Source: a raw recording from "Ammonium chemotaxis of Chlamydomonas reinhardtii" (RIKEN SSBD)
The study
The authors test how this swimming green alga responds to ammonium. Cells in ammonium-free medium, about 2 mm deep, lie in a 100 mm dish between agarose blocks with 21 mM or no NH4Cl; a gradient develops by diffusion over 24 h. Wild types, motility, phototaxis and ammonium-transport mutants and AGG1 transgenic lines were compared, mostly in whole-dish photographs.

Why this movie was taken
It is the collection's one microscope clip, giving a cell-scale view of the dish assay. It shows live CC-124 (agg1-), reportedly about 10 h after setup, in colour transmitted light on an inverted microscope (10x/0.25). There is one panel and no added marker: green is the cells' own pigment. The field holds single cells and a cell aggregate; cilia are not resolved. Both blocks are outside the field and the direction of the ammonium source is unknown. There are 119 frames; the archive lists 2 s per frame (0 to 236 s), but this is unverified. It is inferred to be a sped-up extract, so free swimmers cannot be followed between frames. Scale is unrecorded, roughly 0.4-0.5 µm/pixel by inference. The compressed movie was halved in size and contrast-stretched.

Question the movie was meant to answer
How do the single cells and the aggregate behave during the recording, and do position, shape or cell distribution change?

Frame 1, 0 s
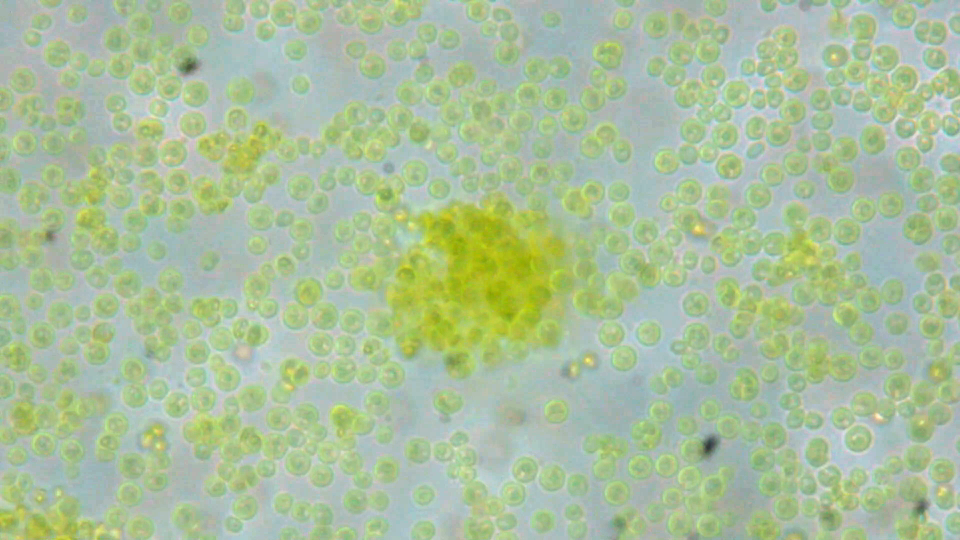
The dish holds a crowded population of *Chlamydomonas*, mostly single rounded cells lying in or near one focal plane, probably close to the dish floor, around a compact multicellular aggregate. Each cell's green comes from chlorophyll in its cup-shaped chloroplast; the small central spot or ring in many cells may be the pyrenoid, where carbon is fixed. Cell diameters vary, as expected in a population of mixed age and cell-cycle stage.

Chlamydomonas normally swims with two anterior cilia and steers by altering their beat. Ammonium is its preferred nitrogen source, and CC-124 is known to carry nit mutations that prevent growth on nitrate, so finding ammonium matters. The experiment asks whether cells accumulate along a diffusing ammonium gradient; this clip asks what individuals and aggregates do within it.

The aggregate absorbs more strongly than its neighbours because its cells are stacked several deep, and its blurred margin shows that it extends out of focus. Smaller clumps nearby suggest clustering at several scales. Cells could have adhered, failed to separate after division, or settled together; one frame cannot distinguish these. Nor can it show who is swimming, and with the source direction unknown, the uneven spacing is not evidence of chemotaxis.

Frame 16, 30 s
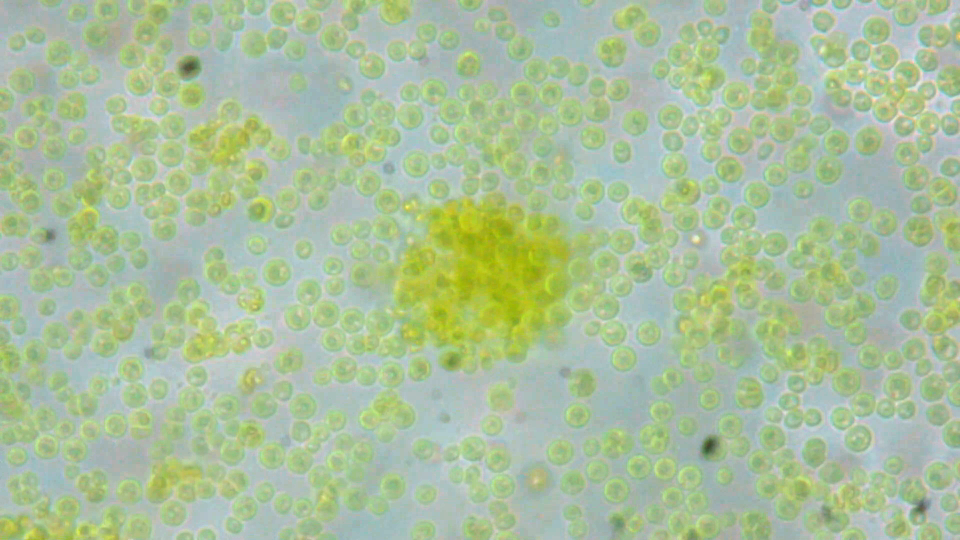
The population is splitting into cells that hold their ground and cells that relocate. Several single cells just below the aggregate and in the sparse area above it keep their places, while elsewhere neighbours rearrange and gaps fill or open. The stationary cells and fixed debris rule out stage drift or a flow carrying everything along. Diffusion should move a cell this large only a few micrometres in 30 s, so the larger rearrangements probably reflect ciliary swimming, surface gliding, or jostling by active neighbours. The cells that stay may be settled or attached by their cilia.

The small clusters turn over faster than the aggregate. Left of it, cells gather into a loose clump by about 16 s that persists, while the clump on its right reshapes. The aggregate keeps its position and approximate size, although its margin and visible cell pattern change, consistent with cells shifting within a cohesive mass or exchanging at its surface. The relocations show no shared direction, so they give no evidence of chemotaxis.

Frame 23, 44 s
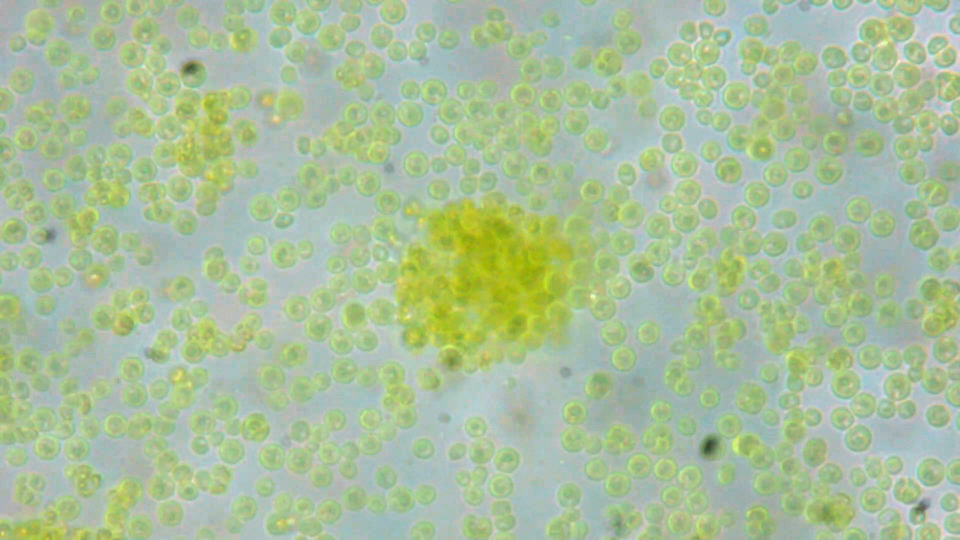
The population looks layered: a mostly settled carpet of single cells, with mobile cells travelling over and between them. To the right of the aggregate, many single cells keep their neighbours throughout the 14 s. A more strongly absorbing cell appears among them at about 40 s and is gone by 42 s, and another lies over the carpet at 44 s. Arrivals and departures that fast fit active cilia-driven movement, probably swimming near the floor, although the path of each cell is lost between frames.

The small clumps are exchanging members or deforming. On that same side, one clump is drawn out at 30 s, then its lower cells disperse while a small core persists. The clump up and to the left of the aggregate lengthens and shifts slightly. Such short-lived contacts suggest weak adhesion or repeated encounters, rather than daughters held in a shared wall.

The aggregate stays in place at nearly constant size, showing no clear net recruitment or dispersal. Local movements still share no direction.

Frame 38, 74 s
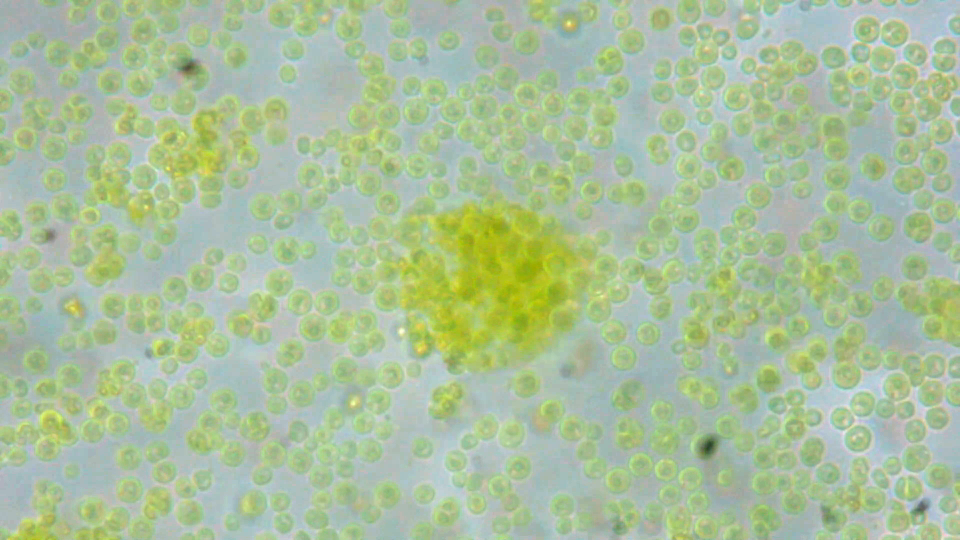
The small clusters keep assembling and breaking up while the main aggregate persists. Right of the aggregate, strongly absorbing cells gather into a tight knot by about 54-60 s, string out by 64 s and are loosely scattered by 74 s, which fits brief contacts among motile cells better than firm adhesion. A denser mass also appears at the far right edge by 74 s, but it could have formed there or moved in.

One small clump behaves differently, travelling as a unit. It drifts in from the left of the aggregate's lower margin, lies close beneath it by about 52-56 s, meets another cell by 60-64 s and remains there, still lobed, at 74 s. It was therefore not shed from the aggregate; it may be a few sister cells still joined or a firmly stuck group, carried by its own cilia or pushed. The aggregate's margin reshapes, with no clear net growth.

Some settled cells right of the aggregate hold their places and show internal partitions, probably daughters inside a mother wall; dividing *Chlamydomonas* normally lack cilia, which would explain their immobility. Cells below the aggregate have now rearranged, so staying put is not permanent for all. No shared direction emerges.

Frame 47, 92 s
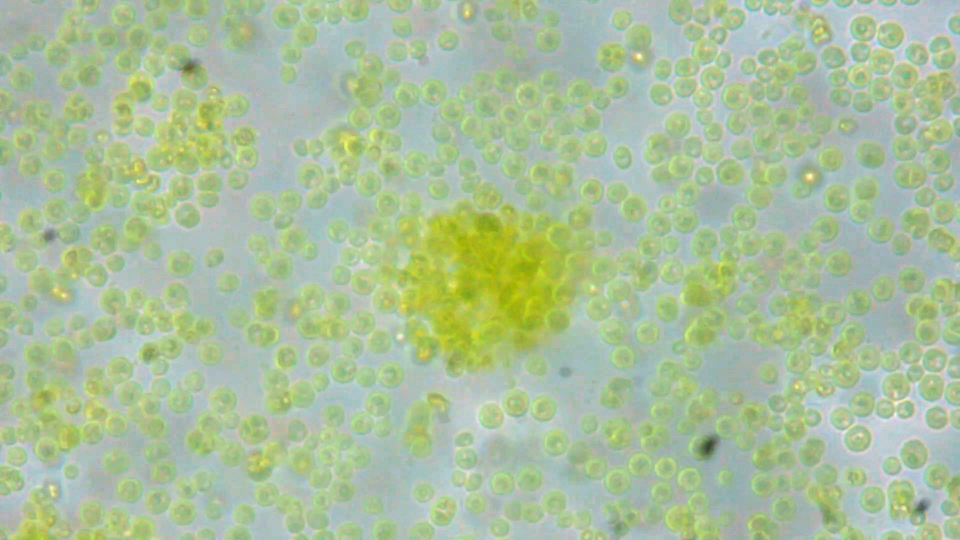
The small clusters keep trading cells while the main aggregate holds together, and this interval shows how fast the turnover can be. The dense mass at the far right edge shrinks by 76 s and is largely gone by 80 s, leaving scattered cells; it either swam off or broke up. The clump below the aggregate lasts longer: its small lobed cells stay together through about 86 s, stretch out at 88 s and are no longer recognisable as one group by 90-92 s, when a row of three larger singles has formed beside the site. So a contact can hold for half a minute and then change within a few seconds. The upper-left clump loosens, whereas a knot right of the aggregate gains strongly absorbing cells by 84 s and persists, so gathering and dispersal run side by side.

The aggregate's inner cell pattern and margin change without clear net growth, probably because its members are still motile. Partitioned cells to its right stay put, supporting the idea that they are dividing and lack working cilia. Bright-centred cells appear briefly, probably swimmers out of focus acting as lenses. No common direction emerges.

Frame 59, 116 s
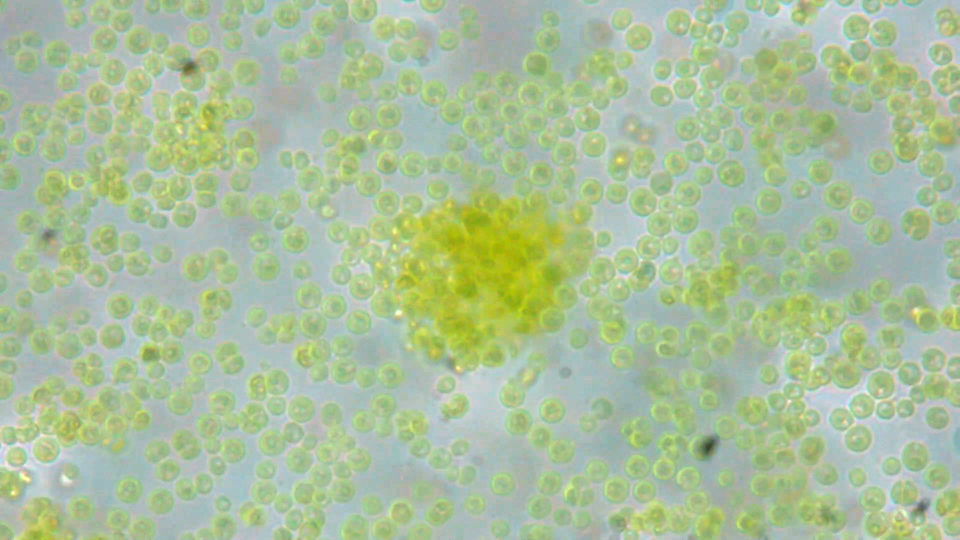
The population keeps trading cells around fixed points: clusters persist here although their membership changes. Right of the aggregate, the strongly absorbing knot rearranges by 100 s and is drawn out by 116 s, but stays at the same site while satellite cells come and go. Nearby, a second chain forms by 100 s, is prominent at 108 s and thins by 116 s. Motile cells probably pause or stick weakly there, perhaps against settled neighbours.

Resting cells are held only loosely. The row of three below the aggregate opens by about 104 s and is rearranged by 112 s, its members moving by about a cell diameter or less, so they were either resting or nudged by the bright-centred cell that appears beside them. By contrast, a dark cell left of the bright gap keeps its place throughout; it lies over a small dark speck fixed to the floor, which deepens its tone, so its lobed look is not evidence of division. The large singles beside that gap also hold.

The aggregate stays near its place at similar size, its left margin still loose and shifting. More absorbing cells appear toward the upper right by 116 s, but movements elsewhere share no direction.

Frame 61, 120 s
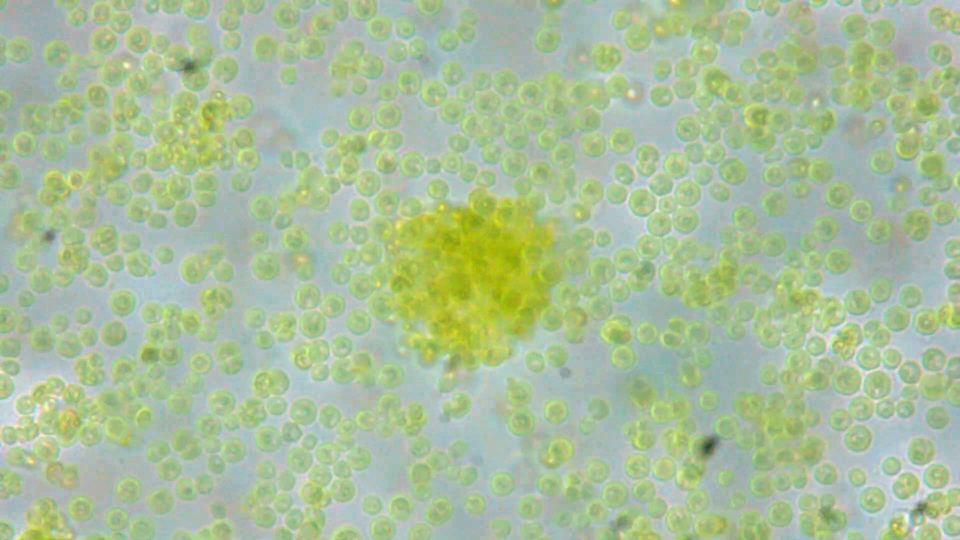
The aggregate's upper cells slide to the left over the settled carpet, so the mass is deformable rather than rigid. Its blurred right margin draws in, mostly between 118 and 120 s, uncovering single cells beside it, while its left margin advances by a similar amount and fills in; its centre moves by a little under half a cell diameter. Since both edges move the same way, this is a small displacement of the pile rather than loss of cells from its right side. Neighbouring singles and debris stay put, so the stage did not move. Members beating their cilia probably rock or rearrange the upper layers, though jostling by swimmers or local flow could also push them.

Among the settled cells to the right, a strongly absorbing cell or pair becomes a compact, lobed cluster by 118 s and remains at 120 s. Assembly this fast fits motile cells meeting, not division. The nearby chain rearranges, but the older knot keeps its site, as do the large singles and a partitioned cell. A dense band in the upper right at 118 s has loosened by 120 s. Traffic among the singles remains local, with no shared direction.

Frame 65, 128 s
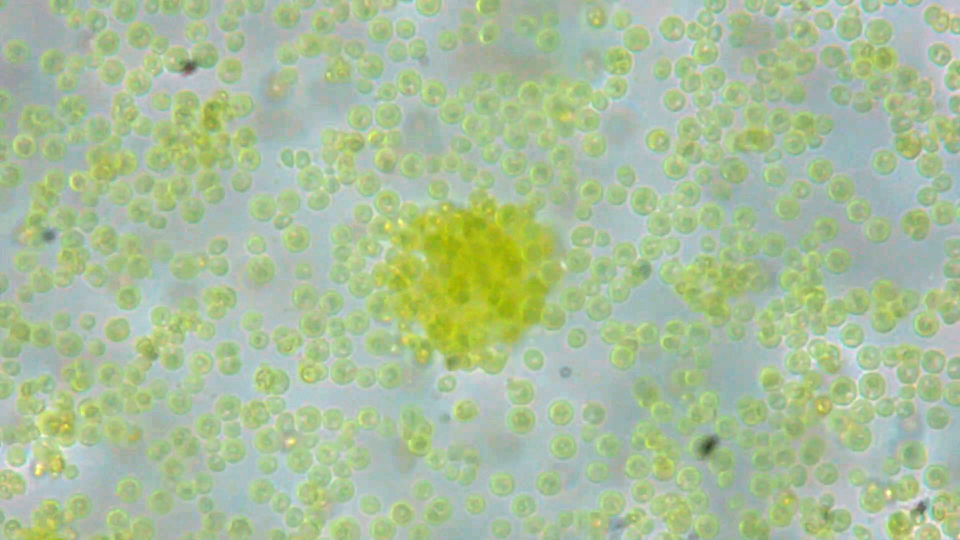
The settled carpet keeps its places while motile cells pass over it and the small clumps loosen or regroup. To the left of the aggregate, bright-centred cells, probably swimmers out of focus, each appear for a single frame: one in open space at 124 s, another beside a resting pair of cells at 126 s. By 128 s that pair remains in place, as do nearby doublets, so this traffic left them undisturbed.

One strongly absorbing cell nearby holds steady through 126 s, then shifts and takes on two unequal parts by 128 s. It had been lying over a dark speck fixed to the floor, and as the cell slides aside the speck shows beside it, so this is movement off an obstacle rather than division. The clump toward the lower left gathers more absorbing cells by 128 s, while the lobed cluster just right of the aggregate loosens by about 124 s, so its contacts were weak. The older knot further right becomes paler but keeps its site.

The aggregate edges slightly further left by 122 s, then holds its size and position, with cells still loosely arranged along its left margin. Among the singles, again, no shared direction appears.

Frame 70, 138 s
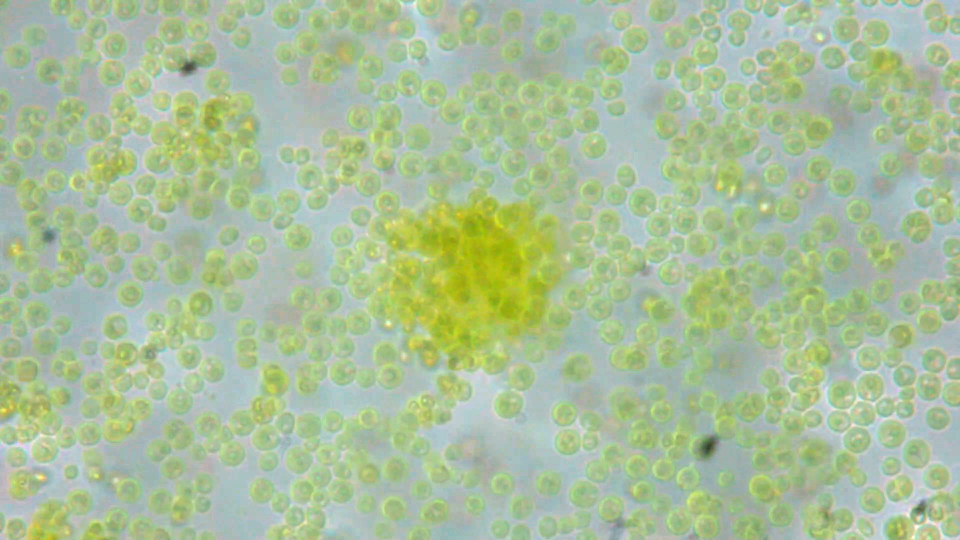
The aggregate's cells shift within the mass: its lower-left part becomes paler and looser while the densest region sits toward the upper right, so cells there have probably spread or thinned in depth. Overall size and position barely change, again indicating a deformable, weakly held cluster.

To the right, motile cells keep crossing the settled carpet. An elongated, strongly absorbing pair shifts by 130 s and is gone by 132 s, and bright-centred cells, probably out of focus, appear at 136-138 s. One strongly absorbing cell and several large singles nearby hold their places. The older knot tightens from 132 s and is compact at 138 s on the same site, so its earlier paling was reversible.

A small lobed clump gathers or rises into focus below the aggregate from 132 s and lies near its lower margin by 138 s; fusion is not shown. To the left, a doublet that had rested in one place moves by nearly a cell diameter between 132 and 134 s with its two cells still joined, so paired cells can be pushed or carried without separating. No shared direction emerges among the singles.

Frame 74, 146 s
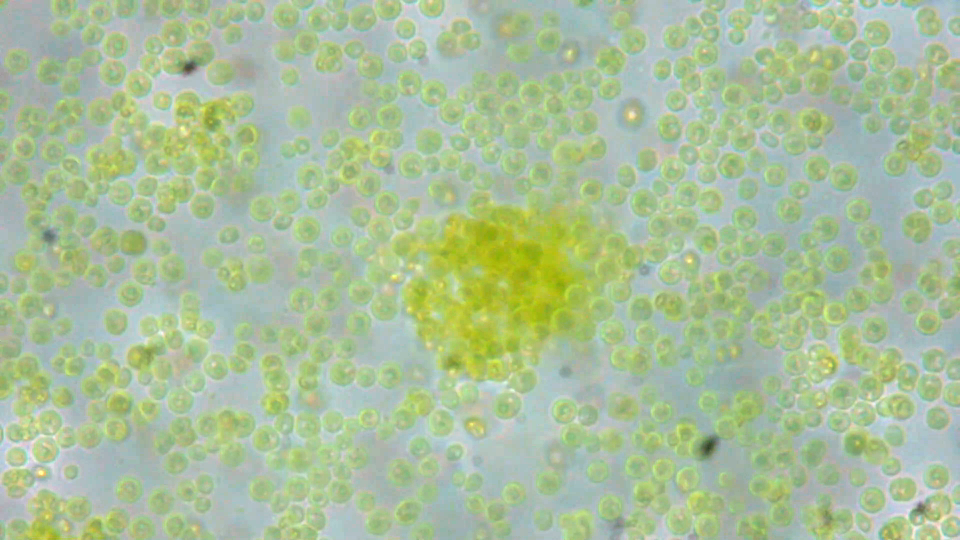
The aggregate shifts to the right by a little over one cell diameter as a cohesive but deformable mass. Most of this happens between 138 and 140 s: its left margin draws in and its right side spreads over neighbouring singles, more than undoing the small leftward shift of 118-122 s. The right-hand part travels farther than the left, so the pile is stretched and thinned: a cleft opens on its left side, is clear at 142-144 s and partly fills by 146 s, and the lower-left part stays paler. Floor debris and single cells below hold still, ruling out stage drift. Unbalanced ciliary beating by its members probably pushes it, though jostling by swimmers or local flow is possible.

The small lobed clump below it stays separate, visible at 140-144 s and blurred by 146 s, so it did not fuse. One strongly refractive cell there moves away by only about a cell diameter over 140-146 s, far slower than free swimming; surface gliding is one possible explanation. Right of the aggregate, a loose clump thins into singles, while the upper-left clump persists. One shift does not indicate chemotaxis.

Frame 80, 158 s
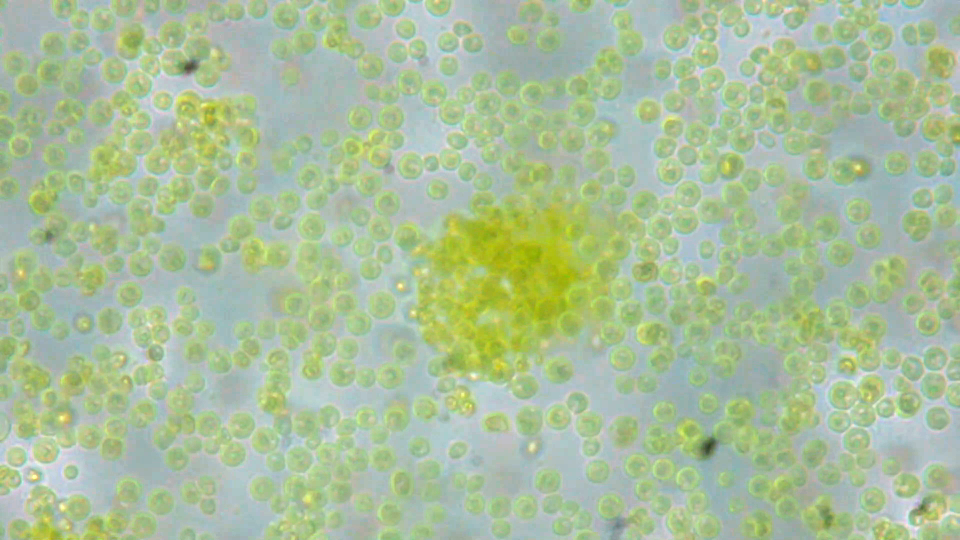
The dark mark left of the aggregate, beside a bright gap, is a speck fixed to the floor over which cells come and go. A strongly absorbing cell lying across it shifts away by about one cell diameter by 148 s and is gone by 152 s, uncovering the speck. A small pale cell beside it then centres on the speck by about 154-158 s, and the two together look like a greyish body. The two-part look here was therefore overlap, not division. Farther toward the upper left, a strongly absorbing cell leaves by 148 s and a paler one is seen at its site, probably a settled cell that it had covered.

Nearby, absorbing cells gather into a loose cluster around 150-154 s and spread out by 158 s, again implying weak contacts. Several bright-centred cells appear together at 152 s and others at 156-158 s, so traffic above the carpet continues.

The aggregate does not return to the left after its shift, and its lower-left part becomes looser still. The small lobed clump below it, apparently of four cells, keeps its grouping as it moves about a cell diameter toward the right, so it was not newly shed. No shared direction emerges among the singles.

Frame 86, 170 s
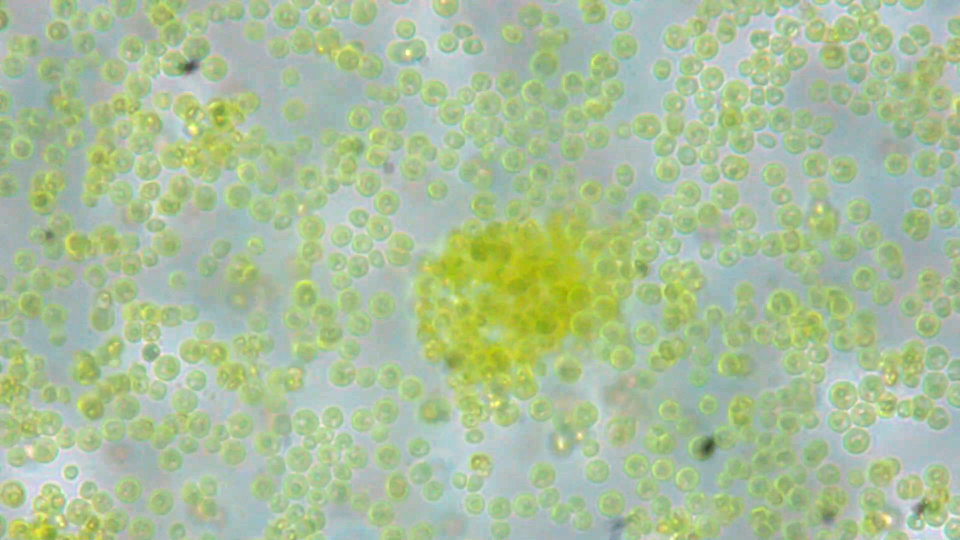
The aggregate settles downward by more than half a cell diameter, mostly between 160 and 168 s: its upper edge draws back while its lower margin extends, until it reaches the small lobed clump that had stood just below it. By 170 s the two are in contact, though fusion is not shown. Floor debris stays fixed, so the mass itself moved and deformed, probably as its motile members rearranged, although jostling or local flow could contribute. Its lower-left part remains loose, with pale gaps inside that widen around 162-166 s and persist at 170 s, so the thinning that followed its rightward shift has not reversed.

To the left, a column of absorbing cells forms by 162 s, lasts to 168 s and has broken up by 170 s, as new clusters gather on both sides of the bright gap. The small greyish body holds its place while singles around it relocate; it is probably a small resting cell over a fixed dark speck, which explains its tone without requiring that it be dead. The upper-left clump opens a gap by 170 s. No shared direction emerges among the singles.

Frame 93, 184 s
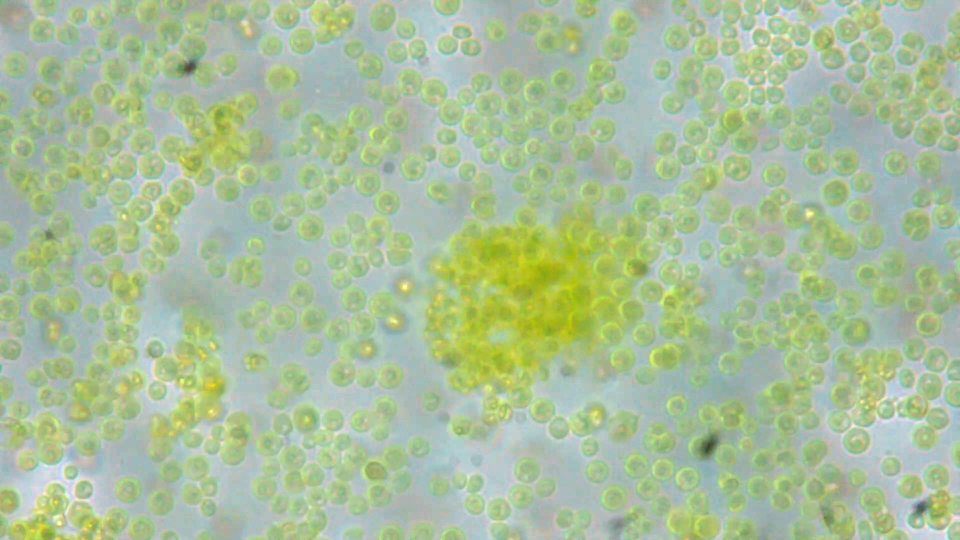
The aggregate creeps to the right again, by roughly half a cell diameter. Its left margin draws in gradually, mostly after 176 s, while floor debris holds still, so its cells moved as a loose unit, probably pushed by members' cilia or jostled by swimmers. The paler gap inside persists, and the lower margin pulls back from the small clump, which is left standing below by 184 s, so their contact was not lasting fusion. Two rightward shifts are too few to imply chemotaxis with the source unknown.

The upper-left clump is still open through 182 s, then looks compact by 184 s as its gap closes, perhaps because cells settled over it. Absorbing cells to its left spread out by 180 s, while singles form a chain below it, bordering the sparse area. Cells across that space hold their places, as does the small greyish body. Near that body, absorbing cells gather into a loose cluster by 184 s. Bright-centred cells, probably out of focus, appear beside the aggregate at 182-184 s. Exchange remains local.

